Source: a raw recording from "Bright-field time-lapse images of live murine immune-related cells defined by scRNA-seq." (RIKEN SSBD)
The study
Single live mouse cells were filmed, isolated with an automated cell picker and profiled by single-cell RNA sequencing, which gave each cell its type. One set covers three cell lines (T cell, leukemia, hematopoietic progenitor); another covers primary CD4+ T, CD8+ T and B cells from blood.

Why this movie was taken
It is one of many recordings in a collection pairing live-cell images with sequencing-defined types. This cell was assigned to the leukemia line; the file name suggests the three lines were imaged as a mixture. Greyscale bright field, Nikon Ti2-E inverted microscope, 20x objective, one focal plane, no reporter: brightness is optical contrast and depends on focus. 30 frames, 1 min apart, 0 to 29 min. The field is a 32 x 32 µm crop, enlarged 4x (bicubic) to 0.08 µm per pixel, with fixed contrast and no frames dropped or averaged. The crop appears re-centred on the cell in each frame (inferred), so travel cannot be measured. No treatment or control is recorded; medium, temperature and substrate are unknown.

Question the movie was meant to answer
No specific question is recorded; what do this cell's outline, size and internal texture look like over 29 min, and do they change?

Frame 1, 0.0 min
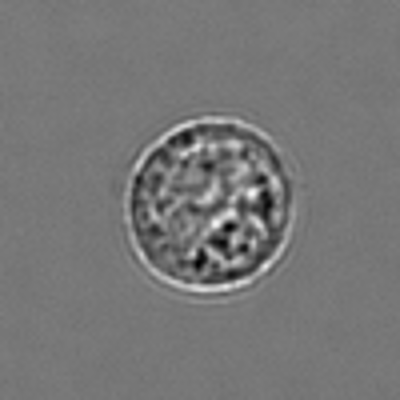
This is a single mouse leukemia-line cell. Such cells typically have a large nucleus surrounded by cytoplasm packed with mitochondria, vesicles and other granules. Beneath the membrane, a contractile actin-myosin cortex generates tension that, without strong adhesion, pulls the cell toward a sphere, while osmotic balance sets its volume. Local weakening of the cortex can produce blebs, and actin polymerisation can push out protrusions. A near-sphere is not this line's only state: three other recordings of the line mostly show elongated or lobed cells that push out protrusions several micrometres long. The recording asks whether outline, size and internal texture hold steady over 29 min in a cell whose type was assigned by sequencing; no treatment is recorded.

At the start the cell is nearly spherical, about 13-14 µm across, with a smooth, continuous edge and no bleb, uropod, lamellipodium or cleavage furrow, so its cortex appears evenly tensioned and it is not visibly spreading or dividing. Weak adhesion, mitotic rounding or damage could each leave it this round. The interior is polarised: coarse, high-contrast granules cluster against one side, whereas the opposite side is finer-grained. The finer region is probably the nucleus, displacing organelles into the thicker cytoplasm beside it, but no nuclear envelope can be traced. Unlabelled granules cannot be identified, and their contrast depends on focus. The even edge fits an intact cell, but without a dye it does not report membrane integrity.

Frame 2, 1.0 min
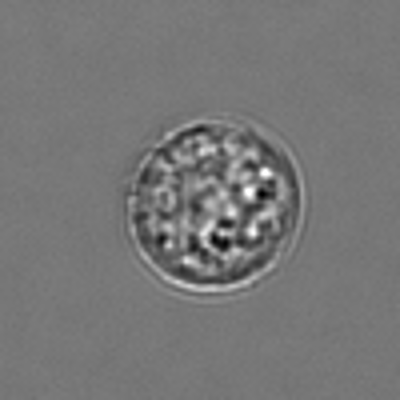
The cell no longer keeps an evenly rounded cortex. Its margin beside the coarse granules now stands outward as a broad, shallow bulge, with steps of roughly 0.5-0.8 µm where it meets the rest of the edge and a faint, granule-poor rim; the cell is about 0.5 µm wider through it. A low bleb would fit: where the cortex weakens or detaches from the membrane, internal pressure drives cytosol outward faster than organelles follow. A thin actin-driven protrusion is also possible, and one frame does not separate them. The rim has dimmed around most of the cell, so focus changed too and may account for part of the step. The wider outline does not by itself mean the cell gained volume.

Inside, granules have rearranged within a minute. The coarsest remain on the same side, but the cluster is less sharply bounded, and distinct granules now appear across the formerly finer half, so placing the nucleus there is less secure. Motor transport and cytoplasmic stirring could do this, as could the cell rolling or shifting through focus.

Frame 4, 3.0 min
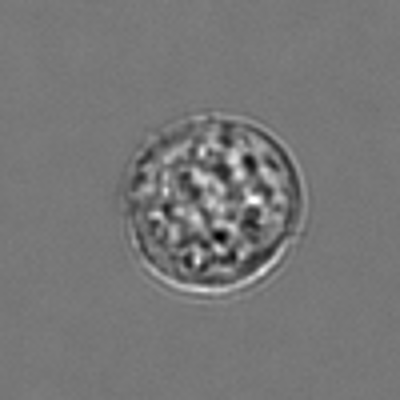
The cell keeps remodelling its margin locally without changing overall size, staying close to 14 µm across and near-round, and its interior turns as a body. Between 2 and 3 min the granule field swings by about 16° in the image plane, its lower part moving away from the bulge. The cell is therefore free to rotate slightly, as a weakly attached cell would be, or its cytoplasm turns within the cortex. The bulge beside the coarse granules has not collapsed. Its lower shoulder looked smoother at 2 min but is now a sharp notch, and a faint second notch near the top of the cell suggests the raised sector may have widened. On the opposite side, the once-clean edge turned ragged at 2 min and still has small, low irregularities. Uneven actin-myosin tension, with low blebs or small ruffles forming where the cortex is weaker, would fit. A tilt or focus shift could account for part of the edge change.

The granules also rearrange among themselves: the conspicuous pair beside the bulge has broken up or left focus, leaving coarse granules spread over nearly the whole cell, although a dark one below the centre seems to persist. The initial polarity therefore was not a stable arrangement in this view, and the nucleus cannot be placed.

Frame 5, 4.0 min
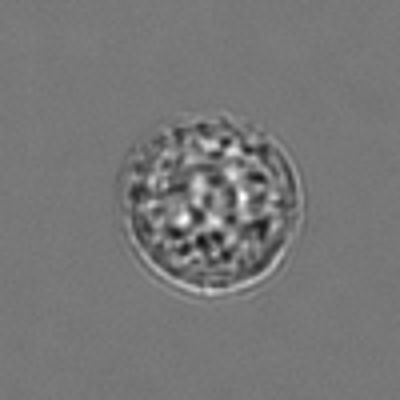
The cell appears to be drawing part of its raised margin back in while the cortex becomes irregular elsewhere. The bulged sector, which reached from near the top of the cell round to the sharp lower notch, now spans a shorter arc, and that notch has softened into a shallow step. This would fit bleb retraction, in which actin reassembles under the detached membrane and myosin pulls it inward, a process that takes about a minute or two in other cells. Over the same minute the upper margin lost its smooth line and turned ragged, with granules almost at the edge. Small new blebs or ruffles are possible, but a tilt or uneven focus could also blur that side.

The lower margin stays smooth and overall diameter stays near 14 µm, so the remodelling is local. Granules have reshuffled too far to follow individually; several dark ones now gather below the centre. A faint arc above the centre might be a nuclear border, but one frame cannot establish that.

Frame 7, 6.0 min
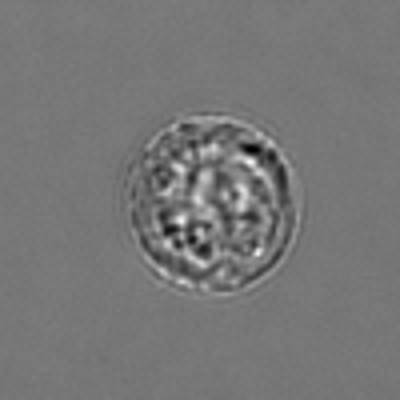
The cell pushes its raised margin out again, then regains an almost even outline while its interior turns. At 5 min the sector beside the coarse granules stands out with a sharp lower notch, so the retraction I suggested at 4 min was at most brief. By 6 min that notch is gone and the ragged upper margin is smooth, while diameter stays near 14 µm.

The bulge may not simply have collapsed. A curved internal boundary now runs inside that margin and toward the bottom, separating the granular interior from a paler peripheral band. Cytosol filling a broad, low bleb outside the older cortex could produce this, with the cortex still holding organelles back. The curve could instead be a nuclear border or a membrane fold, and a focus change may have helped reveal it.

Dark granules remain grouped below the centre but now lie farther from the bulge. Much of that shift fits a turn of the granule field by about 18° in the image plane between 5 and 6 min, rather than transport of the cluster alone; a turn could also bring a different stretch of cortex into view. New dark streaks lie within the upper part of the band, so it is not granule-free throughout. Continued, reversible change at the margin fits a mechanically active cell, although slight rotation and refocusing contribute.

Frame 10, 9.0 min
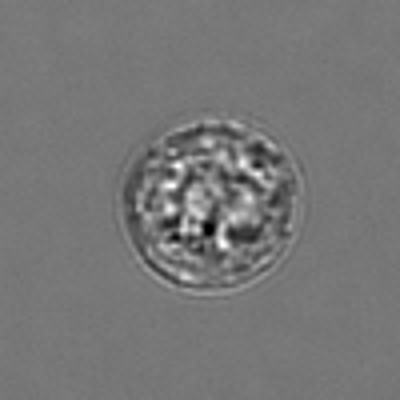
The cell is losing the continuous boundary inside its raised margin, while staying near-round and about 13-14 µm across. The curved line is still visible at 7 min, breaks up by 8 min, and by 9 min can no longer be followed. If it was an older cortex beneath a low bleb, its disassembly under a newly formed cortex would fit. However, the texture within the outer 3 µm on this side is about as strong at 9 min as at 6 min, so the frames show a lost boundary rather than a measurable inflow of organelles. Its rapid loss makes a stable nuclear border less likely, though a focus change could also hide the curve.

The dark granules below the centre hold together throughout, even as their shapes change, and a compact dark spot and a broader patch stand out beside them at 9 min. The granule field turns by no more than about 6° in any of these minutes, which argues against a large roll of the whole cell, and the cluster is probably held by cytoskeleton or packed against the nucleus. Small notches that come and go at the margin suggest continued local cortical remodelling, with no sustained protrusion or furrow.

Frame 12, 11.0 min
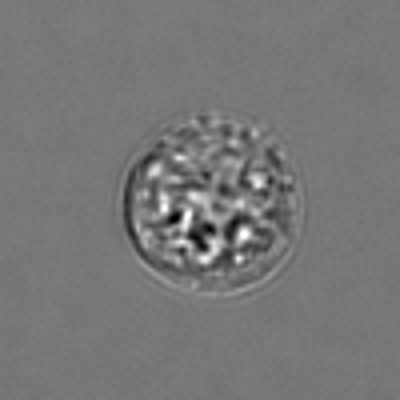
The cell changes most in new sectors of its margin while staying near-round and about 14 µm across. Beneath the previously smooth lower margin, a granule-poor crescent opens at 10 min and is clear by 11 min, running toward the old lower notch and ending near a small angular shoulder; texture just under the bottom membrane falls to about half its level at 9 min. A shallow new bleb filling with cytosol would fit, as would a cortical layer that excludes organelles. The rim is also unusually faint over this same sector, so a tilt that put the bottom of the cell out of focus could erase granules there without any cytosol moving. The upper margin meanwhile becomes ragged, with granules reaching the edge. Small blebs or ruffles are possible, but tilt or defocus could contribute.

The dark cluster persists below the centre but reorganises: two compact dark bodies dominate at 10 min, then give way to several elongated ones around bright spots. Short-range organelle movement within a confined region probably explains this, though focus alters their contrast. Finer texture now lies above the cluster, but no nuclear border is traceable. No furrow or sustained protrusion has formed.

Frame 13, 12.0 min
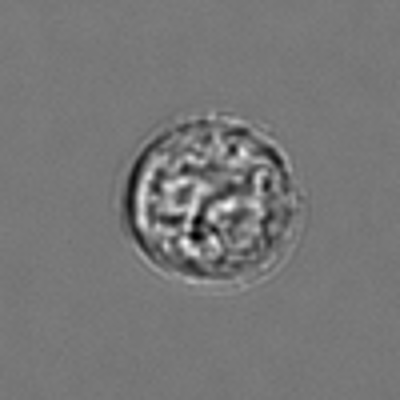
The cell settles back to a more even outline, and the cortex seems to have drawn in beneath its lower margin. The ragged upper edge is again a nearly continuous contour, and the granule-poor crescent at the bottom has thinned, with only a faint, wider rim toward the lower notch side. If the crescent was a shallow bleb, actin reassembly and myosin contraction could retract it within this minute. However, the edge also becomes darker and thicker around much of the cell, so a focus change probably contributes, and the slightly smaller diameter, about 13-13.5 µm, is not secure evidence of volume loss.

The dark cluster reduces to a compact body below the centre, joined to a curved dark strand. A finer-textured patch a few micrometres wide lies beside it, where a bright granule sat before. Organelles may have rearranged around a nuclear lobe or large vacuole, but with focus shifting, neither can be identified. No furrow or sustained protrusion appears.

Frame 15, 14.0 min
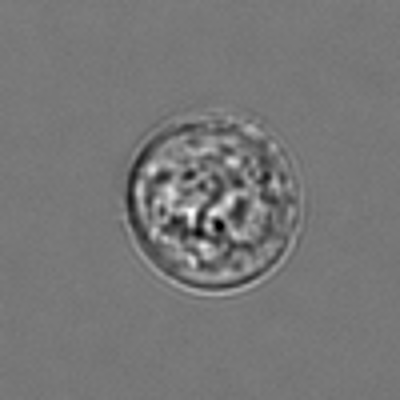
The cell fills out to a rounder outline as its lower sector expands again, so the cortical retraction suggested at 12 min was temporary at most. By 13 min that sector follows an almost circular arc, and by 14 min its edge is smooth and sharply defined, with a granule-poor rim inside it. Internal pressure pushing out a weaker cortex, which is then re-tensioned, would fit. Diameter is again near 14 µm, giving no sign of lasting volume loss. The upper margin near the old bulge differs: a tiny bright bump at 13 min gives way to a beaded, indistinct edge, perhaps from small blebs or ruffles, although tilt could sharpen one side and blur the other.

The dark cluster stays below the centre but breaks into several bodies, then regroups around one compact spot. A curved dark strand like the one at 12 min is absent at 13 min and visible again at 14 min, so it may be a lasting structure, such as a nuclear fold or aligned organelles, passing through focus, or a new arrangement.

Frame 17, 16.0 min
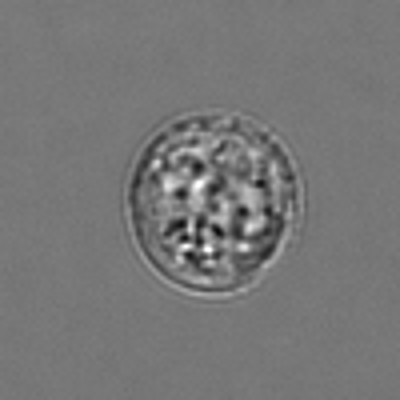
The cell breaks the near-circular outline it had regained, as the margin around the old lower notch draws inward. A small step appears there at 15 min. By 16 min it has become a short flattened stretch between two shoulders, with dark material close beneath it, while the bottom margin stays rounded and smooth. Because the irregularity persists and widens, local cortical contraction is plausible. Equally, the neighbouring sectors may have swelled past a stiffer stretch of cortex. The repeated notching here could mark a lasting mechanical boundary, but at 15 min the step, about 0.6 µm, also falls where the rim switches from bright to faint, so a difference in focus between two sectors could sharpen or mimic it. The upper edge still carries small irregularities, and diameter stays near 14 µm.

The compact dark spot below the centre survives to 15 min, then gives way to elongated dark bodies around bright spots, much as at 11 min. The curved strand is gone in both frames, making a lasting nuclear fold less convincing. A finer-textured, roundish patch near the top could be a nuclear lobe or vacuole. Changing edge contrast means that focus probably contributes to these internal changes.

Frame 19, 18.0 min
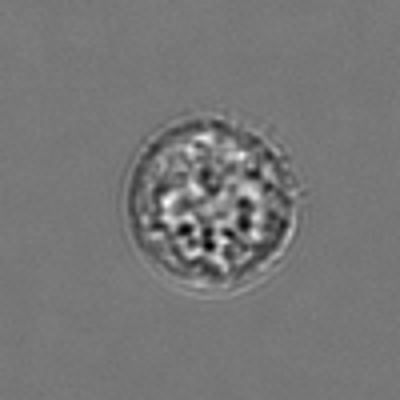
The cell's cortex briefly evens out, then becomes angular again on the same side. By 17 min the flattened stretch has filled back toward a circular arc, as expected if local contraction relaxed. By 18 min a blunt corner with a tiny projection stands near the stretch's former upper shoulder, and the margin above it is beaded, perhaps with small blebs or ruffles. This recurrence modestly supports a persistent difference in cortical stiffness there, but tilt could contribute. A paler, granule-poor crescent also returns along the bottom, outside an irregular dark boundary. Cytosol entering a shallow bleb could produce it, though the edge contrast changes too, so focus is not excluded. Diameter stays near 14 µm.

The dark granules persist in the lower half; by 18 min they form a loose arc of compact bodies reaching toward the angular side. The roundish patch near the top is lost by 17 min, weakening my suggestion of a nuclear lobe or vacuole.

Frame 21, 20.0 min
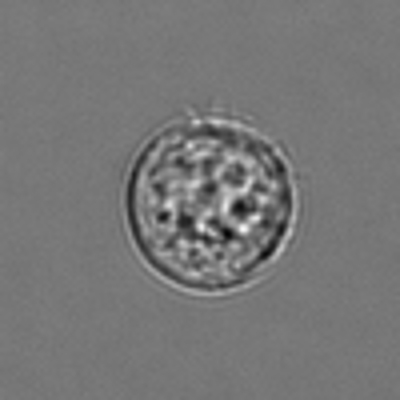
The cell relaxes the angular side of its cortex and returns to a nearly circular outline, after a brief disturbance on the opposite side. At 19 min the upper margin there turns pale and indistinct, with a slight step near the top and granules held back from the edge. A shallow, quickly retracted bleb would fit, but by 20 min the edge is dark and crisp around most of the cell, so refocusing or tilt probably contributes. The bottom crescent has also gone, with fine texture now close to the membrane. Near the old lower notch, a dark, thickened stretch of margin ends in a small step. A local cortical difference is possible, but the rim changes from bright to faint at exactly this step, so part of it may be a focus difference between the two sectors.

Tiny projections now stand at the top instead of at the former corner, perhaps microvilli or small ruffles. The dark bodies persist as a looser arc, with one compact body beside the centre, while finer texture occupies the bottom. Diameter stays near 14 µm, without a furrow.

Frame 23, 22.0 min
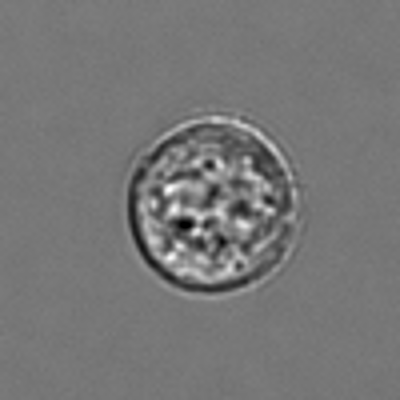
The cell pushes out fresh granule-poor margin in two sectors, with the clearest expansion around the old lower notch. The dark, flattened margin there at 20 min becomes indistinct at 21 min. By 22 min, a thin, nearly straight line lies close to its former position, with a clear band and a rounded membrane outside it. This fits a shallow bleb that has lifted off an older cortex still holding organelles back, and a bleb recurring here would point to weak membrane-cortex attachment. A membrane fold is also possible, and the boundary between bright-rimmed and dark-rimmed sectors lies near this place, so the recurrence is only weak evidence for a lasting mechanical weakness.

The upper margin turns ragged at 21 min, then becomes a smooth arc by 22 min, with granules withdrawn beneath it and small steps at both ends. A second broad, low bleb is plausible, though refocusing could sharpen this edge. The tiny projections are no longer visible, so they were short-lived or left focus.

The dark arc persists: its body beside the centre enlarges, then fades, while another on the far side darkens, perhaps through movement in depth. Diameter stays near 14 µm.

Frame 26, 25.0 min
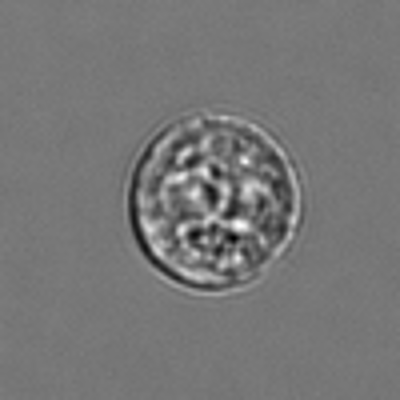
The cell may be completing another cycle of bleb expansion and recovery around the old lower notch. At 23 min the granule-poor band there extends up the same side, beneath a faint, multiply lined margin; at 24 min it persists inside a more continuous edge. By 25 min fine texture reaches almost to the membrane, and the lower part of this sector has flattened, ending in a step of about 0.7 µm near the bottom. Cytosol may have spread beneath detached membrane, with organelles entering as the older cortex broke down and a new one pulled inward. In blebbing carcinoma cells, endoplasmic reticulum enters through gaps in the remnant cortex (PMC7817837). The return of the flattened stretch fits a local mechanical difference, but the rim again switches from bright to faint at the step, so focus is not excluded.

Between 23 and 24 min the granule field turns by about 10° in the image plane, opposite to the earlier turns, carrying the lower dark bodies toward this side. The bodies persist and by 25 min form two clusters with smaller ones between them. Another, beside the centre toward the bleb, darkens by 24 min and then fades, so movement in depth is likely. A curved outline now surrounds a patch above the clusters, but one frame cannot identify it as nuclear. Diameter stays near 14 µm, without a furrow.

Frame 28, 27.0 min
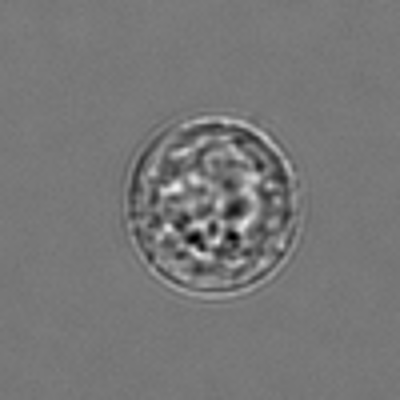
The cell fills out the flattened stretch near the old lower notch within a minute, then keeps a broad cap of clear margin at the top. By 26 min the lower margin is a smooth arc without the step, as expected if local cortical tension relaxed, while a granule-poor crescent lies under the upper margin, with slight shoulders at both ends. Cytosol entering a low bleb ahead of the organelles would fit. At 27 min the cap remains, its inner side marked by a dark line on the old bulge side. The cell stays near 14 µm across and is only as slightly oval as in many earlier frames, so the cap does not measurably lengthen it. The edge contrast evens out over the same interval, so refocusing or tilt could contribute.

The two dark clusters below the centre persist, and the body beside the centre returns and enlarges, supporting movement in depth. The curved outline seen at 25 min is lost by 26 min; another appears higher up at 27 min, so neither is a secure nuclear border.

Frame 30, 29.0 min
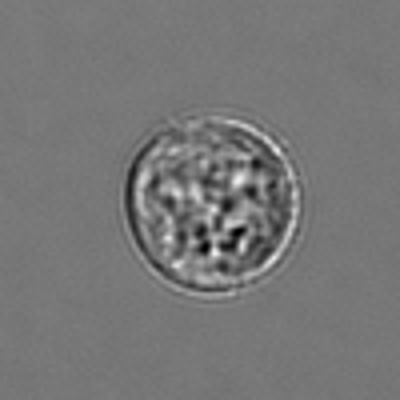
The cell ends the recording still changing its margin locally, with no lasting change in size or overall shape. Around the old lower notch, the margin turns indistinct and stepped at 28 min, then becomes a rounder, sharper arc by 29 min, with a small step left near the bottom. Another shallow bleb expanding and re-forming its cortex would fit. The repeated activity of this sector would suit a local mechanical weakness, but the final step lies where a bright rim gives way to a faint one, as several earlier steps did, so the weakness remains a guess. The clear cap at the top persists at 28 min but is poorly defined by 29 min, when its shoulder away from the old bulge becomes a broken, ragged edge with a tiny projection. Small ruffles or cortical retraction are possible, but opposite edge contrast on the two flanks suggests that tilt or focus contributes.

The dark clusters below the centre merge into an arc, then separate again, probably as organelles jostle within a confined region. The body beside the centre shrinks but remains. No nuclear border persists. Diameter stays near 14 µm, and no furrow or sustained protrusion formed in the 29 min.

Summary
This leukemia-line cell stays near-spherical throughout, probably because actin-myosin cortical tension balances internal pressure with little adhesion, while small sectors of its margin shift and recover. It is unusually quiet: three other recordings of the line mostly show elongated or lobed cells reaching about 6-8 µm beyond their round body, whereas this outline reaches only 1-2 µm. It began smooth-edged, with coarse granules on one side (0 min). By 1 min a shallow bulge had risen beside them, and the granules were soon spread more widely. A curved boundary inside that margin appeared at 6 min and was lost by 9 min. Clear margins came and went at the bottom (10-11, 14 and 18 min), around the old lower notch (22-24 min) and at the top (22 and 26-28 min). Low blebbing would fit, but the steps are only about 0.5-0.8 µm, and focus and tilt changed as well. The interior turned by about 16-18° at 2-3 and 5-6 min and about 10° back at 23-24 min. Dark bodies below the centre kept regrouping. No spreading, division or sustained protrusion occurred.

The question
The movie answers this partly. Outline and size are answered clearly within its resolution: the cell stays near-round (long axis at most 7% above short axis) and about 13-14 µm across from 0 to 29 min, with no lasting trend, although one plane cannot exclude small volume changes. Local steps and clear margins last one to a few minutes (1-5, 15-16, 22-25 and 26-28 min); each is only about two image samples high. Internal texture changes almost every minute: the interior resembles itself moderately after 1 min, but after 3-5 min little more than unrelated views do. Local texture changes no faster here than in the three other cells of the line. Dark bodies nevertheless remain mostly in the lower half (6, 14, 20, 29 min). Slight rotation explains some of the rearrangement; the split between organelle movement, rolling and focus stays unresolved, and no nucleus can be identified.

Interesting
1. This cell stays round while others of its line elongate and protrude. It may be weakly attached, rounded for mitosis or damaged. Mitotic rounding raises cortical tension, and blebs are rarely seen in early mitosis (PMC7423972), but no chromosomes or furrow can be seen here. Confidence in the contrast is moderate, with only three comparison cells; confidence in any cause is low. DNA, viability and adhesion labels on the same cell would separate these.

2. The margin around the old lower notch repeatedly stepped or lifted (3, 5, 15-16, 20, 22, 25, 28-29 min). The cell may have a weak or stiff cortical patch there. Confidence is low: several steps (15, 20, 25, 29 min) fall where the rim switches between bright and faint, and outward sectors usually have fainter rims, as either thin blebs or defocus would give. Labelled membrane, actin and myosin in fast z-stacks, with a surface landmark to follow rotation, would test this; myosin inhibition should suppress true blebbing.

3. The dark bodies regrouped while staying mostly below the centre, even as the interior turned back and forth. They could be vesicles, lipid droplets or mitochondria confined by the cytoskeleton or nucleus. Confidence in the persistent group is moderate, but in its identity low. Organelle and nuclear dyes, with microtubule disruption, would test confinement.

